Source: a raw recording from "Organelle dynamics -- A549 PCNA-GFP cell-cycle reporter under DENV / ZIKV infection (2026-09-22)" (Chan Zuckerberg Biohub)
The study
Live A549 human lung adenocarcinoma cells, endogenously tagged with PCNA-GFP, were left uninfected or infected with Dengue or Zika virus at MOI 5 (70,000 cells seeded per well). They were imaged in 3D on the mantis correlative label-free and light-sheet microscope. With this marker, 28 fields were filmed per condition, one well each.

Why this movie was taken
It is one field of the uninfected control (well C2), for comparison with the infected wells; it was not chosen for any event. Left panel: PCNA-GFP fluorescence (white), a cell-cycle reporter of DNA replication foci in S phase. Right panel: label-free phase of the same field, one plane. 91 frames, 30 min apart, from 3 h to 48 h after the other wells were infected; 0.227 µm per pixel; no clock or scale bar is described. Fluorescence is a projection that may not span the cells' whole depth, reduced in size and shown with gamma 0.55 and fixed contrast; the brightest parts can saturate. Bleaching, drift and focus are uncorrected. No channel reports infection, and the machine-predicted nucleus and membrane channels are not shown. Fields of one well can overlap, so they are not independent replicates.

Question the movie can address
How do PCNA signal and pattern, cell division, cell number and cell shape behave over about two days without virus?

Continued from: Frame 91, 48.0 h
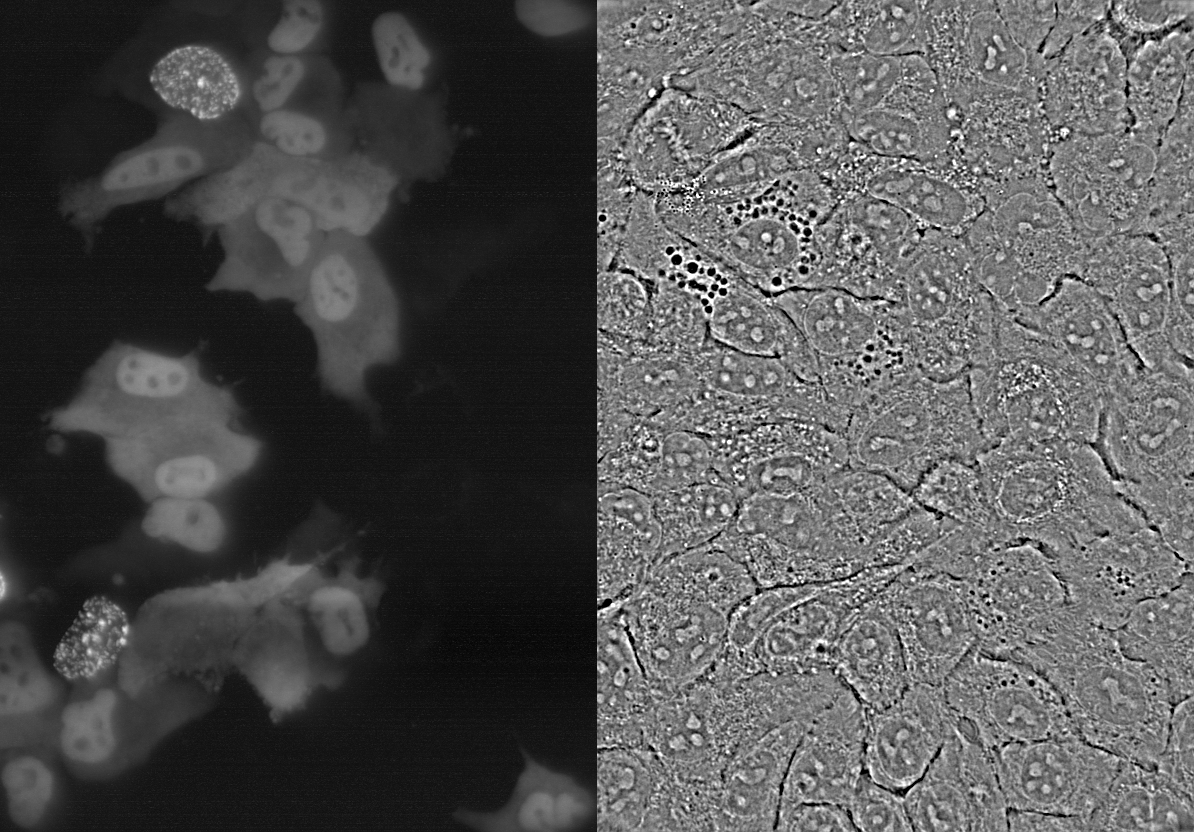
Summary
PCNA clamps polymerases onto DNA, so its pattern reports each cell's cycle stage. In these unsynchronised, uninfected A549 cells, diffuse nuclear PCNA gathers into patchy clumps at S-phase entry, spreads into many fine foci over the next hours, then collects into fewer, larger, brighter foci as late-copied DNA is reached. These disappear within 0.5-1 h as clamps unload. G2 usually lasts 2-2.5 h, sometimes 3-4.5 h. PCNA then disperses when the envelope breaks down, and two daughters form, rebuild their nuclei and regain nucleoli.

Cells replicating at 3 h divide at about 11, 15 and 22 h, and their daughters supply much of what follows. Both daughters of the 15 h division enter S phase at 22 h and divide at 41.5 and 42 h. One daughter of the 11 h division enters at 23 h and divides at 40.5 h; its sister enters only at 35 h. One daughter of the 22 h division replicates from 30 to 44 h and divides at 46.5 h; its sister has not replicated by 48 h. Cells with little PCNA-GFP also divide throughout. Meanwhile spreading, migration and division close the gaps, and the sheet becomes denser by 48 h while cells are still replicating and dividing.

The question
The movie answers partly. PCNA pattern and division are clear in labelled cells: foci at 3 and 37 h, envelope breakdown beginning at 21 h, and daughters at 11, 22, 41.5 and 46.5 h. S phase lasts about 14-16.5 h where both ends were followed. Four cells were followed from birth to division: their cycles took 24.5, 26.5, 27 and 29.5 h, with G1 of 8, 7, 7 and 12 h. Others held smooth PCNA far longer, one from 3 to 35.5 h before entering S phase. Cell shape is also clear: cells flatten, crawl, round for mitosis and re-spread. Cell number rises, as the phase images at 3 and 48 h suggest, but it was not counted, and migration across the field's edges confounds it. Slow cyclers are under-represented among completed cycles, many cells lack usable PCNA signal, and total PCNA cannot be compared reliably over time. One field cannot show how typical these timings are or reveal any viral effect.

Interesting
1. Daughters differ in how PCNA divides between nucleus and cytoplasm. Those born at 11, 15 and 22 h reached a nuclear level up to about three times the cytoplasmic one within 2-3 h, whereas pairs born at 41.5-42 h were still at about 1.3-1.8 times after 6 h, with nuclei no dimmer but brighter cytoplasm. The contrast is moderately certain; its cause is not. A larger PCNA pool, slower import or thicker cells could each produce it. Volumetric nuclear-to-cytoplasmic ratios with an import reporter would test this.

2. Low-index vacuoles accumulate in a few neighbouring cells from about 38-39 h and are prominent at 48 h. Their presence is fairly certain; swollen endosomes, macropinosomes or stress are guesses. Dextran uptake, LysoTracker and a lipid dye would identify them, and lower light exposure or fresh medium would test stress.

3. S phase is about twice the 7.2 h reported for HeLa cells followed with a PCNA chromobody, while the usual G2 is close to their 129 min [PMC3447815]. Light damage, tagging or cell-line differences could slow replication; the durations are fairly reliable, the explanations speculative. EdU pulses in untagged, unilluminated cells would test them.

4. Sisters can be matched or very different: one pair entered S phase within the same frame, another 12 h apart, and in a third only one sister replicated. Inherited CDK inhibitor or damage signals are plausible but unreported here. Lineage tracing with p21 and CDK2-activity reporters would test this.

